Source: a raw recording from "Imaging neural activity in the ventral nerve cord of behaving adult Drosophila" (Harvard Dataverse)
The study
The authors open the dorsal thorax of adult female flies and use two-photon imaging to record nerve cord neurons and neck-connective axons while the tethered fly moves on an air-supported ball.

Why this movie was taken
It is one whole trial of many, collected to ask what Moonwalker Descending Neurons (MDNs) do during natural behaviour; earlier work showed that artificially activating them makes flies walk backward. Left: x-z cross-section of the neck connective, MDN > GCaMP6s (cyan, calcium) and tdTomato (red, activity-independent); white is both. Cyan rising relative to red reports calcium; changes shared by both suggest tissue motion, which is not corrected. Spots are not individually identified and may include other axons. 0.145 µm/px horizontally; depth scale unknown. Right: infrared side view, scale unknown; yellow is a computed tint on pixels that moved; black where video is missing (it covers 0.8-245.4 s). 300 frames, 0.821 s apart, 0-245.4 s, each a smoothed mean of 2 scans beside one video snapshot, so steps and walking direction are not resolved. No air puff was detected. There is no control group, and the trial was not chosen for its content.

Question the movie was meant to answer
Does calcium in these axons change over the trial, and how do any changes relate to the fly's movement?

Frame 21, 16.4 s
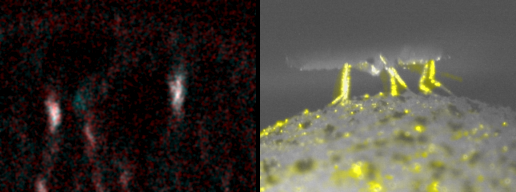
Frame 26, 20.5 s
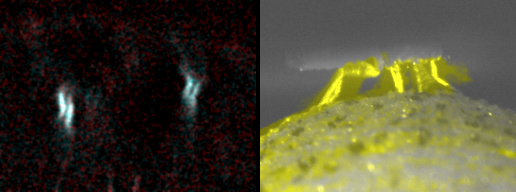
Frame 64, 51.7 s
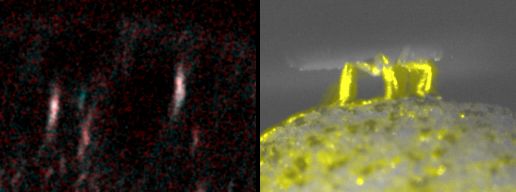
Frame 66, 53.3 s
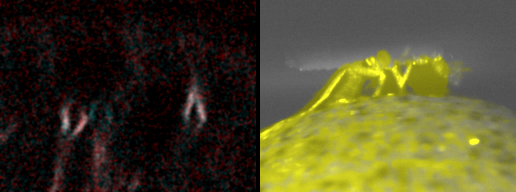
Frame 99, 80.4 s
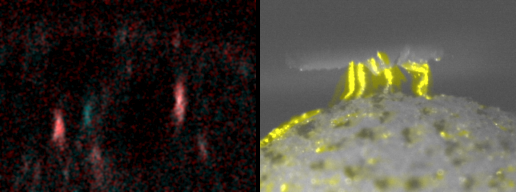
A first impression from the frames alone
Calcium tends to rise around slowing or stopping and to peak as movement resumes. GCaMP6s gains accompany the slowing at 16.4 s and the stop at 17.2-18.9 s, the near-stop at 90.3 s (peak at 92.0 s) and the slowing at 143.7-144.5 s (peak at 147.8 s). At 20.5, 92.0 and 147.8 s the signal is high with movement already back. The measured inverse relation is modest (about -0.35 at a lag of 1-2 s). Because the reporter is slow, the firing could belong to arresting a run, to a brief attempted reversal, or to preparing the restart. MDNs excite Pair1 neurons that can halt forward walking, so a role in interrupting runs is plausible but inferred. Some stops (151.0 s) bring no rise, and the association varies across flies.

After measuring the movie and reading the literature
Backward-walking axons often brighten near stops
In two of three tethered flies, calcium in nerve axons known for driving backward walking was on average higher as the fly slowed or stopped, but fewer than half of the single stops showed a clear rise, and whether this means braking, a brief reversal or something else could not be tested.

Moonwalker descending neurons (MDNs) drive backward walking when artificially activated. The first reader proposed that their calcium rises around slowing or stopping and peaks as movement resumes.

What counts against it comes first. Taken one by one, only 6 of 14 stops in this movie are followed by a clear rise, where shifted data give 3.6; across four movies it is 30 of 72 against about 22, significant in none with the main mask. Some of the largest peaks follow no stop. Signed ball velocity and MDN silencing, which the interpretation needs, are unavailable. A substitute direction measure from ball texture did not predict calcium, although it is weak.

What remains is an average effect. Both axon groups change together (r=0.97), and their green/red ratio is high at stop onset: +0.27 log units in this movie, +0.23 and +0.19 in two trials of fly 3, beyond every circular shift at the main threshold. In the main movie it survives different masks, detrending and a whole-box ratio. At a stricter stop definition some versions lose significance. Fly 1 has three stops and is not significant on average. The claim therefore covers two flies.

The named events are real. Calcium rises with slowing at 16.4 and 144 s and before the brief stop at 90.3 s. The inverse relation with movement is reproduced here (-0.40) and in fly 1, but fly 3 is weakly positive.

'Peaks as movement resumes' cannot be tested here, because 13 of 14 stops last at most two frames. No other movie peaks within a second of restart. However, in one fly 3 trial calcium after restart exceeds the last rest frame, and for its long stops the stop and restart levels do not differ, so stop-locking is not clean.

Tissue motion is a partial concern. Red brightens 3-9% at stops, and control spots brighten in fly 1 and one fly 3 trial, though not in the main movie. The axon ratio changes more than these.

The source paper reports MDN activity before brief backward walking and says the indicator cannot establish order. Slowing must accompany a reversal, so that known signal is the most economical reading, though unproven here. An arrest role is suggested by MDN's partner Pair1, which halts walking, and by one long plateau in fly 1. But in 10 of 12 rests of at least 5 s calcium fell from start to end. What is new is only the stop alignment, a modest average in two flies. The original 30-fps video and treadmill velocities could compare stops with and without reversal.

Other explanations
1. Separate arrest signal (0.12). For: fly 1 jumps at a stop (0.31 to 1.74) and stays high while still for many seconds; MDN and Pair1 are synaptic partners and Pair1 activation arrests forward walking. Against: 42 of 72 stops have no clear rise; in 10 of 12 rests >=5 s the ratio falls from start to end, and only 7 of 12 average above the movie median. Silencing not done.

2. Restart preparation (0.05). For: main peaks at 20.5 and 91.9 s; in 1650, calcium after restart exceeds the last rest frame (-0.29 to +0.03, p=0.009, 12 stops of >=3 frames). Against: in 1606 that change is not significant (p=0.26, 18 stops), and no restart-locked peak within 1 s in fly 1 or fly 3. In 1650's long stops, stop and restart levels do not differ (p=0.79), so the data do not strongly favour stop over restart there.

3. Tissue motion or focus (0.15). For: red rises 3-9% at stops; control spots also brighten (fly 1 centre spot p=0.01 and deep-structure ratio +0.15, p=0.04; 1606 centre spot p<0.004). Against: axon ratio gains are larger, left and right agree, and in the main movie the controls do not follow (centre p=0.31; deep ratio -0.12).

4. Movement bouts or arousal (0.18). For: in 1650 calcium is already raised 2-3 frames before stops, and its rises coincide with bursts of movement. Against: the main fly's motion correlation is negative. Not separated from reversal.

5. Turning or push-down: not testable.

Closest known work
NEAREST: PMC6197219 (source, opened). Same experiments and ratio measure; MDN events precede brief backward walking. Left as new: only the alignment to stop onset, a modest average effect in two flies that may be the same signal seen from another angle.

PMC8298091 (opened passages): adult MDN and Pair1 are synaptic partners; Pair1 activation arrests forward walking. No natural MDN recording in what I read.
PMC6097840 (not opened, abstract): larval MDNs activate backward and inhibit forward locomotion.
PMC13001486 (opened passages): MDN activation made Inx8-knockdown flies pause.
PMC11446846 (opened passages): halting neurons; MDN treated as a backward-walking neuron.
PMC7710706 (opened passages): MDN outputs shift leg circuits from rest or forward walking to backward walking; artificial activation.
PMC9605690 (opened passages): few descending neurons encode resting; backward walking too rare to analyse.

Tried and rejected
- Direction from ball texture: 28-153 of 299 pairs matched; no calcium difference.
- Pre/post contrast at stops: main p=0.03, 1606 p<0.001, 1650 p=0.23, fly 1 p=0.11.
- Single-stop counts: not above chance with the main mask.
- Splits by bout or stop length: inconsistent; 1650 stops >=4 frames show no rise (-0.08, p=0.60).
- Restart alignment: main movie only, where it cannot be separated.
- Earlier draft claims withdrawn: three flies (significant in two) and calcium clearly tied to stop rather than restart in fly 3.
- COULD THE DISPLAY MAKE IT? Two-scan averaging doubles spots when tissue moves, but whole-box ratios keep the effect. Green clips at bright peaks (up to 260 px main), which understates them. Ratios come from gamma-undone 8-bit display values with unknown offsets, so they are relative. The x-z section leaves focus shifts possible. One snapshot per 0.8 s limits order.
- Stop thresholds were mine; p values are not corrected across variants, and the smallest resolvable is about 1/277.

